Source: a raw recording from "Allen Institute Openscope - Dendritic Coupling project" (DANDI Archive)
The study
The authors film calcium at two depths of visual cortex in awake, head-fixed mice on a wheel, to study how apical dendrites and cell bodies of pyramidal neurons are coupled. Mice were habituated to Gabor-patch sequences and natural movies whose patterns were violated in later sessions.

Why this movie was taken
It is one of many recordings in the collection, not chosen for what it shows. Female mouse 621603 (Rbp4-Cre;Camk2a-tTA;Ai93, 160 days) expresses GCaMP6f in layer 5 pyramidal neurons (brighter when calcium rises). Area: posteromedial visual area (PM). Left: nominal depth 20 µm, aimed at apical dendrites; right: 265 µm, aimed at cell bodies, recorded simultaneously. Bright cells can ghost at the same spot in the other panel. Forward movies: 'Touch of Evil' 0.8-9.8 s, 'worms' 10.8-19.8 s, 'Touch of Evil' 20.8-29.8 s, 'flower' 30.8-39.8 s, 'Touch of Evil' 40.8-44.4 s, with 1 s blank screen between. Recorded running speed is 0 throughout. The clip is a 44.41 s excerpt, 160 frames; motion-corrected and denoised by the authors, 3 raw frames (10.7 Hz) averaged per frame, so brief events are blurred. Contrast is fixed but set separately per panel; scale not recorded; view may be rotated or mirrored.

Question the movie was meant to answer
Does calcium activity in the dendritic and cell-body planes change during familiar movies and blanks, and does it vary together?

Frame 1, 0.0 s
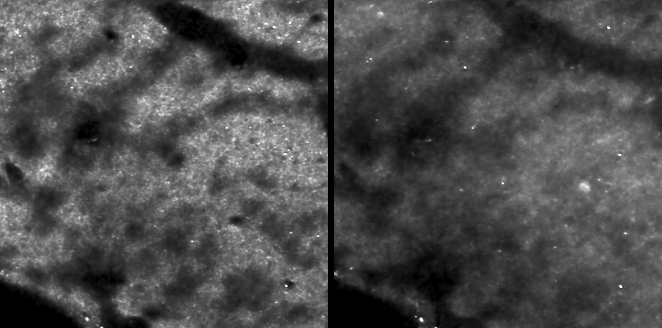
Layer 5 pyramidal neurons are the output cells of this visual area. Each soma sends an apical trunk up to layer 1, where it branches into a tuft. In these cells generally, basal and perisomatic inputs drive spiking, while feedback reaches the tuft; back-propagating spikes and dendritic calcium spikes can link the two compartments, and inhibition can uncouple them. GCaMP6f reports the resulting calcium rises, so filming both depths during familiar movies and blanks asks whether tuft and soma activity change together.

The animal is stationary, and the first movie starts 0.8 s from now. The superficial plane is a dense, grainy felt of fine processes with scattered bright points, as expected for intermingled tuft branches and perhaps spines, interrupted by unlabelled blood vessels. A broad vessel's outline recurs in the deep plane, probably as a shadow cast from above. There, diffuse neuropil dominates and one rounded, soma-like profile stands out; the tiny bright spots may be trunks in cross-section or other processes. Few bright somata could mean quiet cells, whose resting GCaMP6f is dim, or a plane lying above most layer 5 bodies. A single frame cannot separate active calcium from high resting fluorescence, so this is only a baseline.

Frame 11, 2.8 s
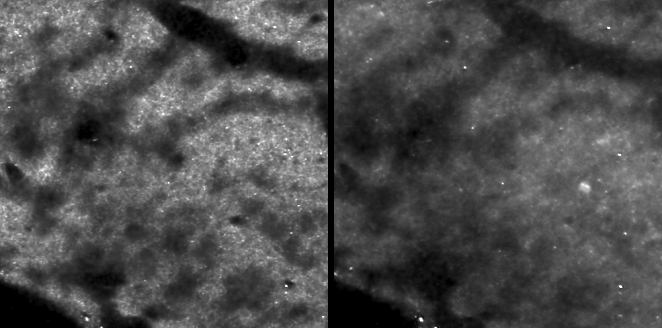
Layer 5 cells show no clear population response as the animal goes from blank screen into the first 2 s of "Touch of Evil": neither the tuft felt nor the deep neuropil brightens broadly after onset. A familiar movie may drive only a sparse set of these neurons, and events lasting a frame or less would be blurred here.

The one soma-like profile stays about equally bright before and after onset. Because GCaMP6f generally decays within about a second of a brief burst, this favours high resting fluorescence, though sustained firing would look similar.

The clearest change started before the film. Two neighbouring deep neurites near the vessel shadow are bright at 0 s and dim steadily through film onset; by 2.8 s one is nearly level and the other has lost about half its excess. This fits calcium clearing after activity in the blank, and the film neither starts nor interrupts it. Fine puncta keep their contrast in both planes, so a focus shift is unlikely. An elongated patch of deep neuropil near the soma-like profile gains modestly by 1.4 s and holds, perhaps local dendrites or axons becoming active. Neither change has a clear tuft partner, so they say nothing about tuft-soma coupling.

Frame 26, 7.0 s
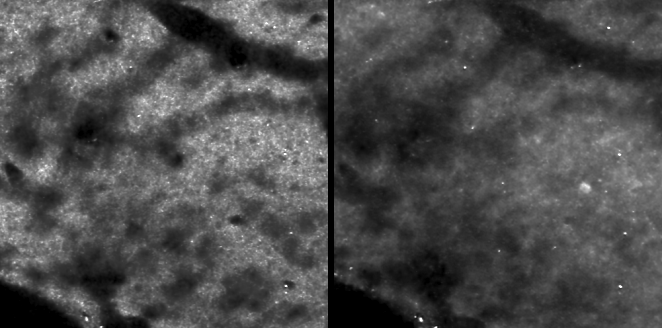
Layer 5 structures in both planes produce the first convincing calcium transients about 2.6 s into "Touch of Evil". In the deep plane, an irregular structure at the field's edge begins to brighten by 3.1 s, and a compact one within the elongated patch noted earlier follows by 3.4 s. The edge site has nearly faded by 4.2 s; the compact site is still bright then but close to baseline by 5.0 s. This fast rise and roughly one-second decay fit GCaMP6f after a brief burst. The soma-like profile and nearby puncta hold steady, so the patch is probably an active structure. The compact site is smaller than the soma-like profile, and a faint streak leads away from it, so it may be a dendrite or the edge of a soma.

In the tuft plane, an oblique process and a neighbouring bright spot at the field's margin light at 3.4 s, peak with the compact deep site at 3.6 s and fade by 4.2 s. They lie far across the field from both deep sites, so ghosting cannot produce the match; only a blurred, faint copy lies beneath them. A short tuft process near the edge site also sharpens weakly. Common drive, chance, or compartments of one wide arbor would all fit, and one occurrence cannot separate them.

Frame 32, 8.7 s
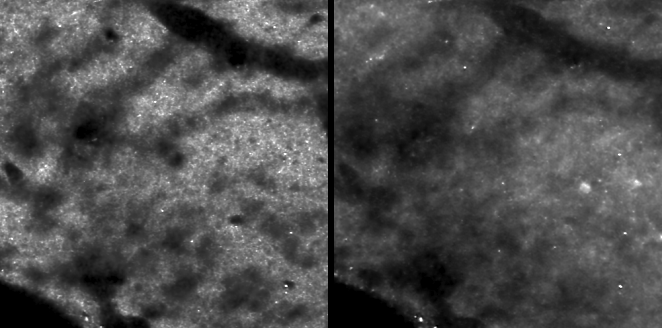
Several deep-plane sites now show a second bout of calcium entry, about 7.9 s into "Touch of Evil". After little change from 7.0 to 8.1 s, a compact site lateral to the steady soma-like profile is slightly brighter by 8.4 s and clearly so at 8.7 s. A small site at the field's edge brightens in that last frame, as does an elongated process in distant neuropil beside two unchanging puncta, so focus drift is unlikely.

This compact site is not the one that fired in the first bout, which stays at baseline throughout. The second bout therefore recruits a largely different set of neurites rather than the same neuron again. Near-simultaneous activity at distant sites favours shared synaptic drive, from the film or from spontaneous network activity, although frame averaging hides the order and chance remains possible.

The tuft plane does not brighten broadly. A short oblique process there, laterally near the newly active compact site, sharpens modestly at 8.4-8.7 s, but it is close to the felt's flicker and cannot be traced to a soma, so coupling remains unproven.

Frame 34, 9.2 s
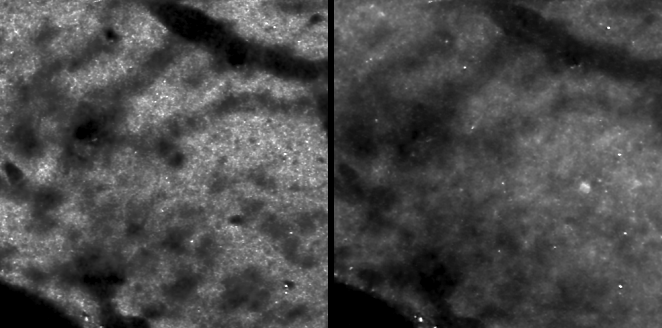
The second bout of activity ends while "Touch of Evil" is still running, so the film's offset at 9.8 s cannot explain it. The compact site lateral to the soma-like profile declines first: it has lost about half its gain by 8.9 s and is only a faint patch at 9.2 s. The small edge site is still bright at 8.9 s and mostly faded by 9.2 s. The elongated process holds through 8.9 s, then drops sharply by 9.2 s, while its two neighbouring puncta and the soma-like profile persist, which argues against a focus shift.

Influx has probably stopped, with buffering and pumps clearing calcium. Decay within about half a second suggests brief bursts; thin processes also clear calcium quickly because of their high surface-to-volume ratio. The staggered decline could reflect different firing durations or compartment sizes.

In the tuft plane, the short oblique process also loses definition after 8.7 s. Its timing loosely matches the deep sites, but the change is near the felt's flicker and no connection is visible, so this is only weak support for coupling.

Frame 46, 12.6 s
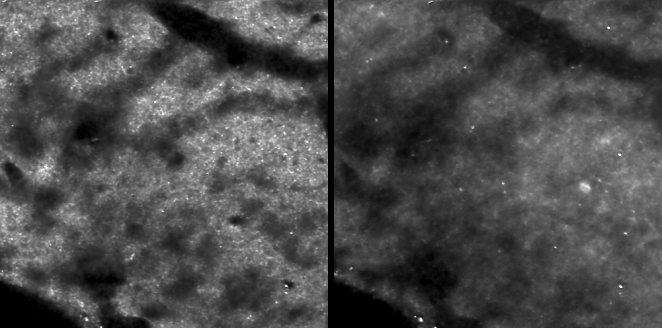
Layer 5 activity stays sparse and local through the end of "Touch of Evil", the blank and the first 1.8 s of "worms", with no broad brightening or dimming in either plane at the transitions. The clearest deep event is a compact site close to the steady soma-like profile: it is at baseline at 10.9 s, bright at 11.5 s and nearly gone by 12.0 s. This fits a brief burst about 0.7 s into "worms", and the site appears distinct from the one active earlier. One occurrence cannot separate a response to the film from spontaneous firing.

At 12.6 s two short, thin processes in the tuft plane, far apart, stand out from the felt, having been indistinct at 12.0 s. Neither has a bright deep counterpart at that moment, so they could be local dendritic calcium entry, or back-propagating spikes from somata outside the deep field. The second after the deep burst is too long a lag for direct back-propagation, so these events do not support coupling.

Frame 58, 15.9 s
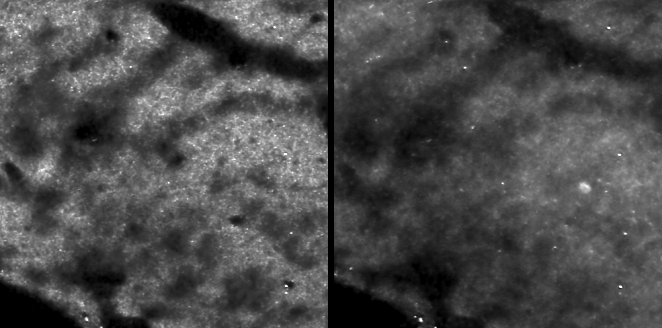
Tuft dendrites produce a clear branched calcium event about 3.4 s into "worms". A short branched process beside a vessel is near baseline at 13.7 s, bright at 14.2 s, much dimmer at 14.8 s and almost back in the felt by 15.9 s. Several connected branches lighting up together suggest calcium entry shared across a small branch cluster, from either a local dendritic spike or a back-propagating burst; the parent soma is not identifiable.

A fainter copy appears at the same spot in the deep plane at the same moment. This is probably optical ghosting, so it does not demonstrate coupling. The deep vessel outlines I called shadows may also be partly such leakage.

A better candidate for coupling follows. From 15.4 s the elongated deep process that fired late in "Touch of Evil" brightens again, peaks at 15.6 s and is fading by 15.9 s. A small group of tuft spots, offset from it by about a seventh of the field's width, rises and falls in the same frames. The offset rules out ghosting, so the two could be compartments of one tilted arbor, or separate cells under shared drive. The soma-like profile stays steady: activity remains local and brief.

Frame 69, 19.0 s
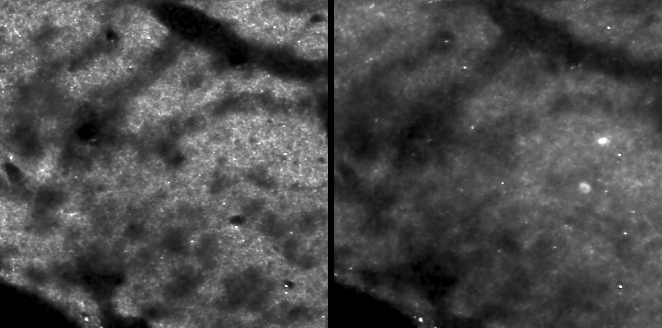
A deep-plane layer 5 structure fires what is probably a strong burst about 8.2 s into "worms", before the blank. The compact site in the elongated patch beside the steady soma-like profile stays near baseline through 18.4 s, starts to rise at 18.7 s and outshines that profile at 19.0 s. It is probably the site that fired about 2.6 s into "Touch of Evil", so its activity is not confined to one film: either broad tuning or spontaneous bursting would fit.

Over those same two frames, a short tuft process and a small spot beside a superficial vessel brighten, both laterally far from the deep site. Neither panel shows a matching bright spot at the other's location, arguing against ghosting. They could share network drive, or belong to one neuron's wide arbor, but no connection is visible. The tuft processes that lit with this deep site in "Touch of Evil" do not reappear, so that earlier pairing was not fixed.

Earlier, a deep site at the field's edge brightened by 16.5 s and had largely faded by 17.0 s. Neither plane brightened broadly.

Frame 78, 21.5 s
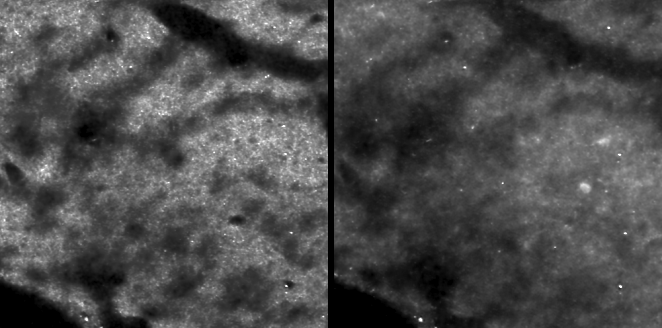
The compact deep structure winds down from its burst across the end of "worms", taking longer to recover than in its earlier event. It is still intense at 19.6 s and falls steadily through the blank, but at 21.2 s it retains about a third of its gain and then levels off. This probably reflects a larger calcium load or some continued firing. A fine streak stays attached as it dims, consistent with a process or the edge of a soma. The tuft process and spot that lit with it are already back near the felt by 19.6 s. That faster decay would fit thin branches, but does not show they belong to the same neuron.

Two other deep sites have brief events. One beside the vessel shadow is bright at 19.6 s and fading by 20.1 s. Another, lateral to the compact site, rises by 20.1 s, peaks at 20.4 s and is largely gone by 20.9 s. It peaks during the blank, so layer 5 activity does not need an ongoing film, though an offset response is possible. In the first 0.7 s of the repeated "Touch of Evil", neither plane brightens broadly.

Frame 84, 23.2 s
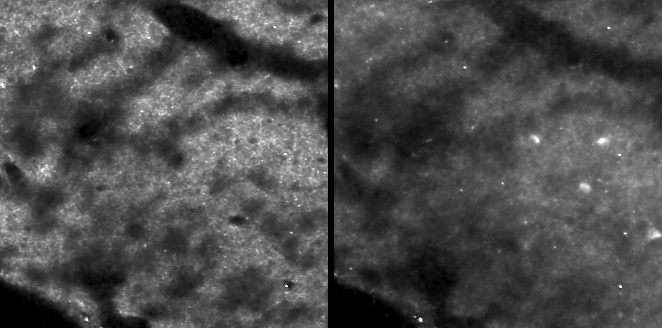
Layer 5 structures are recruited in sequence early in the repeated "Touch of Evil", in both planes. A small deep site rises from 21.8 s, flashes at 22.1 s and fades by 22.6 s; thin beaded tuft processes, nearly half a field away, stand out over exactly those frames. That distance excludes ghosting, so shared drive or one very wide arbor could link them.

A roughly triangular structure at the field's edge, resembling a clipped pyramidal soma with processes, brightens by 22.3 s and stays bright, probably through continued firing. It is at the same place as the edge site that fired early in the first showing. The compact site near the steady soma-like profile, still partly raised and slightly brighter again near 22 s, then jumps between 22.9 and 23.2 s, about 2.4 s into the film, as it did in the first showing. Two structures repeating near the same scene make film-locked drive plausible, although the compact site also fired during "worms" and two showings cannot exclude coincidence. A second compact site lateral to it rises in the same frame.

At 23.2 s a few tuft spots at the opposite margin brighten. One has a deep counterpart at the same place, probably largely ghosting. A short tuft process near the edge structure also sharpens weakly, as in the first showing.

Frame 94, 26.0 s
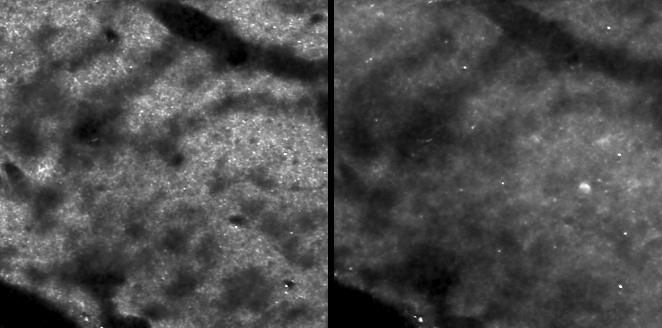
The paired deep sites finish a shared burst while the tuft dendrites become active later, so the two planes are out of step here. Both compact sites are brightest at 23.5 s, remain bright at 24.0 s and have lost more than half their gain by 24.6 s, so shared drive still fits well. For the site near the soma-like profile, this repeats its burst in the first showing, modestly supporting a film-locked response. The triangular edge structure falls steeply from 23.5 to 24.0 s, probably as its firing stops.

A branched tuft process beside a vessel, probably the one active during "worms", is quiet at 24.0 s, appears at 24.6 s, is bright at 24.9-25.1 s and nearly back in the felt by 26.0 s. A deep spot at the same place follows it and at 24.9 s is almost as bright, a far stronger copy than in "worms". Ghosting probably contributes, but a fixed leak would not vary this much, so some of it could be a real deep branch. Lagging the other deep sites by more than a second, the tuft event is unlikely to reflect back-propagation from their burst. Recurrence in both films suggests broad tuning or spontaneous activity.

A broader deep patch near the field's margin also rises slowly, peaks at 25.1 s and stays raised at 26.0 s. The soma-like profile brightens slightly from 24.0 s, possibly through extra firing.

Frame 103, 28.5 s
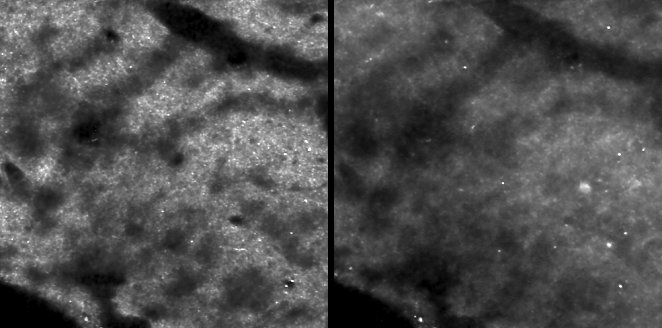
A deep structure and a tuft cluster fire together again as "Touch of Evil" continues, with no broad rise in either plane. The elongated deep process beside two steady puncta brightens from 26.5 s, peaks at 26.8 s and is nearly gone by 27.4 s. A cluster of tuft spots and short branches laterally near it lights over the same frames, as it did more weakly during "worms". The two are offset, so ghosting cannot explain the match, and a repeated pairing is harder to put down to chance. Tuft and trunk of one neuron, or a shared input, would fit; the order cannot be resolved at this frame rate. The deep process last fired in this film about two seconds later into it, and also in "worms", which argues against tight locking to one scene.

A tuft punctum brightens by 27.7 s and stays bright through 28.5 s, but its deep copy at the same spot is probably a ghost. At 28.5 s a compact deep site appears, while a thin tuft process laterally offset from it, faintly visible since 27.7 s, becomes sharper; that order gives no evidence of back-propagation. The soma-like profile dims slightly, consistent with its earlier gain being modest extra firing.

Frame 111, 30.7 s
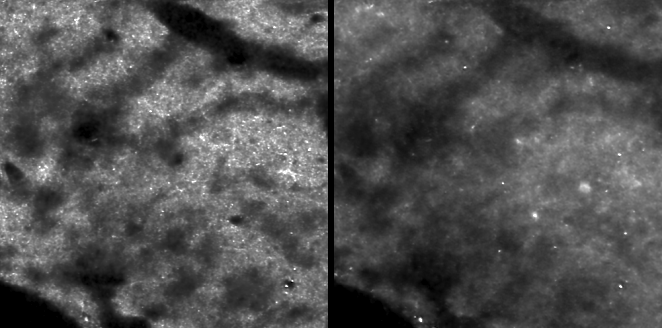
Layer 5 structures in both planes become active together late in the blank, the broadest coincidence between depths so far. At 30.7 s, just before "flower", a branched tuft process stands out sharply and several other thin tuft processes become clearer, while a compact deep site and a separate patch brighten. All were indistinct at 30.4 s. The soma-like profile stays steady. Spontaneous network activity or a delayed offset response could drive this. The deep sites have no clear tuft match directly above, and the haze beneath the branched process is probably ghosting, so shared timing still does not show coupling.

Earlier, the deep site seen at 28.5 s fades by 29.3 s, while the thin tuft process outlasts it and dims by 29.9 s. Another deep site flashes at 29.3 s. The compact site lateral to the soma-like profile, the one active late in the first showing, then fires at 29.6-29.9 s and is mostly recovered by 30.4 s. It rises before the film ends, about a second later than in the first showing, so any locking there is loose. The other compact site, in the elongated patch, stays quiet.

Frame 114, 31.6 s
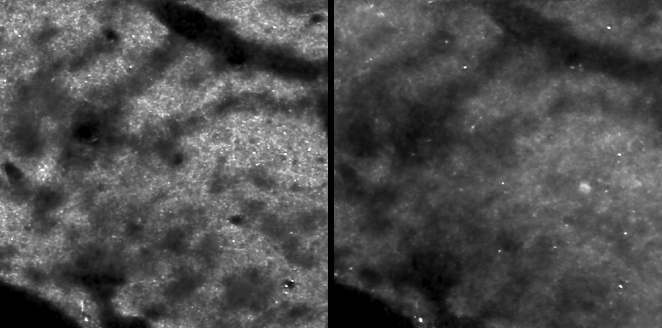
The coincident burst in both planes ends together across the start of "flower" at 30.8 s. Because it began in the blank, the film did not trigger it, and the film's onset does not prolong it much. The compact deep site and the separate deep patch are still bright at 31.0 s, with a small neighbour of the patch brightening then, but all are near baseline by 31.3 s. The branched tuft process follows the same course. This shared collapse fits brief firing under common network drive. It would also fit linked compartments, but no branch connects the sites.

One short tuft process at the field's edge behaves differently. It brightens at 31.0 s, within about 0.3 s of film onset, and remains distinct through 31.6 s without a clear new deep counterpart. That suggests sustained calcium entry, possibly an onset response, though one event cannot exclude chance. The soma-like profile stays steady and neither plane brightens broadly, so recruitment by the new film remains sparse.

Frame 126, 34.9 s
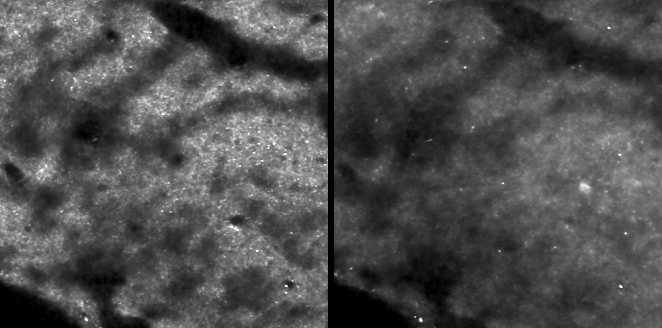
Layer 5 activity falls to a lull early in "flower", broken by one brief deep event about 3.3 s into the film and a tuft event about 4 s into it. The edge tuft process that lit near film onset has largely faded by 32.1 s, so its calcium rise lasted about a second and did not track the ongoing film. Little then happens until 33.8 s, when a small deep spot beside a steady punctum begins to brighten; it peaks at 34.1 s and is nearly gone by 34.6 s, with no clear tuft partner above it. The recurrent site in the elongated patch stays quiet around 2.4 s into this film, when it fired in both "Touch of Evil" showings; that is mildly consistent with film-locked drive, though chance remains possible.

From 34.6 s a short tuft process beside a small vessel brightens, and it is sharp at 34.9 s. It is not one of the branched processes seen before, so a further branch is being recruited. Its deep counterpart position barely brightens, and the soma-like profile is roughly steady. Local dendritic calcium entry, or back-propagation from a soma outside the deep field, would both fit.

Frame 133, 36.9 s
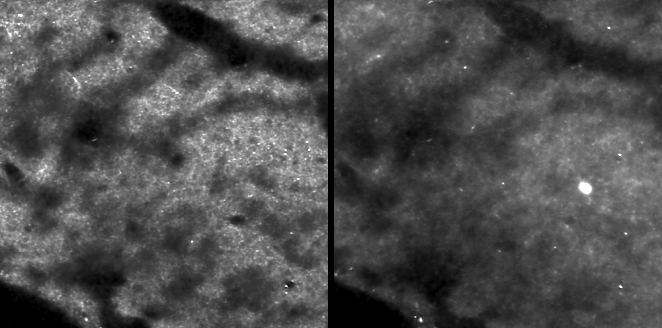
The steady soma-like cell finally fires what is probably a strong burst, about 6 s into "flower". It is near baseline through 36.3 s, slightly brighter at 36.6 s, then outshines everything around it at 36.9 s, while nearby puncta stay constant. Calcium filling the whole profile fits voltage-gated entry during a rapid spike train. It also strengthens the view that this is a healthy soma whose earlier glow was mainly resting fluorescence.

A deep-tuft pair fires first. The elongated deep process is already bright at 36.3 s, and the tuft cluster laterally near it brightens then and peaks with it at 36.6 s; both are dimmer by 36.9 s. This is their third clear joint event, after one in "worms" and one in "Touch of Evil", each with matched rise and fall and the deep site never later than the tuft. That is the best evidence for coupled compartments so far, although a shared input to two cells would look alike. Other thin tuft processes peak at 36.6 s too. Because these events precede the soma's main rise and lie far from it, back-propagation from this burst cannot explain their onset. Directly above the soma only a trace appears at 36.9 s, which leaked light would explain.

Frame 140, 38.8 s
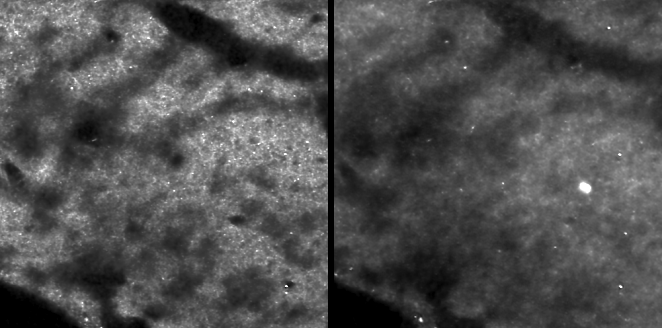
The soma's burst peaks near 37.1 s, about 6.3 s into "flower", and calcium then falls slowly while the film continues. Short processes light up on opposite sides of the soma at the peak and fade by about 38.0 s, probably proximal dendrites filling with calcium during the same spike train; this strengthens its identification as a neuron. The soma remains very bright at 38.8 s, as expected if its larger volume clears calcium slowly or some firing continues. Display saturation hides the exact time course.

Tuft activity follows a different course. A tuft process far from the soma, active since before the peak, dims, brightens again at 37.7-38.0 s, weakens by 38.3 s and is nearly lost in the felt by 38.8 s, so independent dendritic input or another parent cell is likelier than back-propagation from this soma.

Directly above the soma, the tuft plane gains a faint hollow ring at 37.1-37.7 s. Its place and outline match the soma, with the dark centre where a nucleus would exclude GCaMP, so it is probably a ghost of the bright cell rather than a tuft response. A small tuft spot nearby flashes at 37.7 s, after the peak. The cell's tuft could also lie elsewhere, so coupling is still untested.

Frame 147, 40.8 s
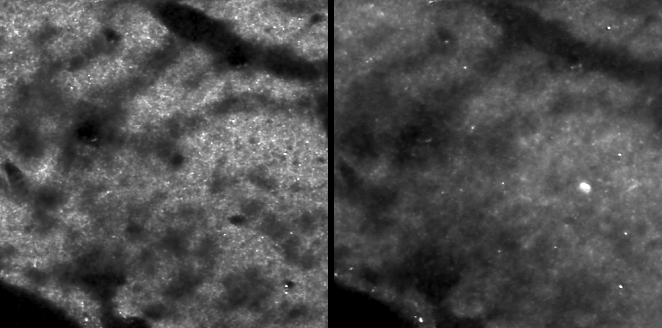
The layer 5 soma is slowly clearing the calcium from its burst through the end of "flower" and the whole blank. It dims gradually from 38.8 s but is still the brightest structure in the deep plane at 40.8 s, almost 4 s after its peak. That is longer than GCaMP6f's usual decay of about a second after a brief burst. Some firing probably continued, or a large calcium load is being cleared slowly in a cell with abundant indicator, which buffers calcium. Persistent brightness and slow recovery can also mark an overfilled, stressed cell, so my "healthy" was too strong. The film's offset at 39.8 s causes no obvious step in the decline.

Elsewhere in the deep plane, the broad patch near the field's margin that rose after 24 s brightens again, peaks at 39.7 s and fades over the blank; it starts during the film, so offset did not trigger it. A patch lateral to the soma, near the site that fired at 8.7 and 29.6 s, is only slightly more distinct by 40.8 s.

Two short tuft processes near one corner of the field brighten briefly, one in the blank at 39.9-40.2 s and the other at 40.8 s as "Touch of Evil" begins. The second rises too early to attribute to the film, and neither resembles the soma's slow signal.

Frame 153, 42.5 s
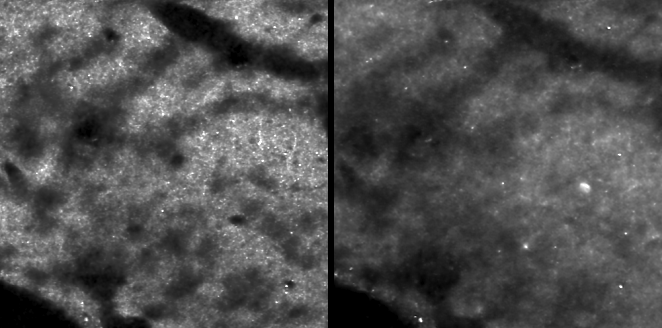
A deep site and two thin tuft processes repeat their joint event 1.4-1.7 s into the repeated "Touch of Evil", while the layer 5 soma drifts back toward its resting calcium level. Well away from the soma, a compact deep site rises from baseline at 41.9 s to bright at 42.2 s and brighter at 42.5 s. It is at the same place as the small site that flashed about 1.3 s into the second showing. A faint oblique streak runs from it, so it is probably a dendrite crossing the plane, with calcium entering during a brief burst.

The tuft processes that sharpen over those same frames are the same beaded ones that lit with it in that showing. They lie nearly half a field away without an evident deep copy, so ghosting is excluded. Two joint events at similar film times make a shared, scene-related input plausible; one neuron with a wide arbor would also fit, though no continuity is visible. The pair did not fire then in the first showing, so any locking is unreliable.

The soma dims steadily without a step at film onset, so clearance or waning firing still explains its slow tail, and recovery weakens the idea of a permanently overfilled cell. The nearby patch fades after 41.6 s without a burst.

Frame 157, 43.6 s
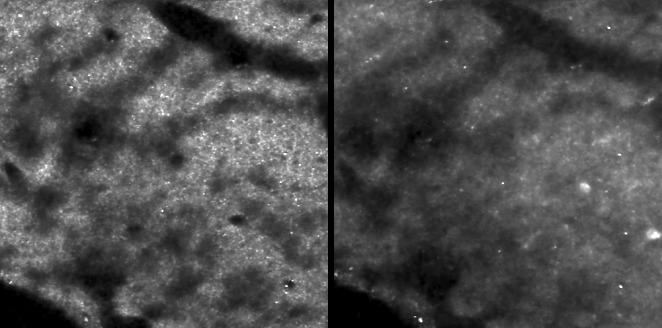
A layer 5 structure clipped by the field's edge fires a burst about 2.2-2.8 s into the repeated "Touch of Evil". It begins to brighten at 43.0 s, jumps by 43.3 s and stays bright at 43.6 s. Its broad, irregular body and faint extension suggest a soma or thick proximal dendrite. It is at the same place as the edge structure that burst at 3.1-3.6 s and 22.3-23.5 s, so it has now fired around the same scene in all three showings, with nothing comparable in "worms" or "flower". That is the best case for film-locked drive here, though it is one site among many. Two deep neurites near the vessel shadow, the pair that was fading when the clip began, follow, rising at 43.3 s and more at 43.6 s.

By contrast, the recurrent site in the elongated patch gains only slightly near 2.4 s, which weakens my case for its film-locked response. The central soma keeps dimming. The distant compact site has lost about half its gain by 42.7 s and more by 43.0 s, as expected after a short burst in a small compartment.

The thin tuft processes also fade by 43.6 s. A short tuft process near the edge structure sharpens at 43.0-43.6 s, as it did in the earlier showings, but so weakly that it only hints at a link.

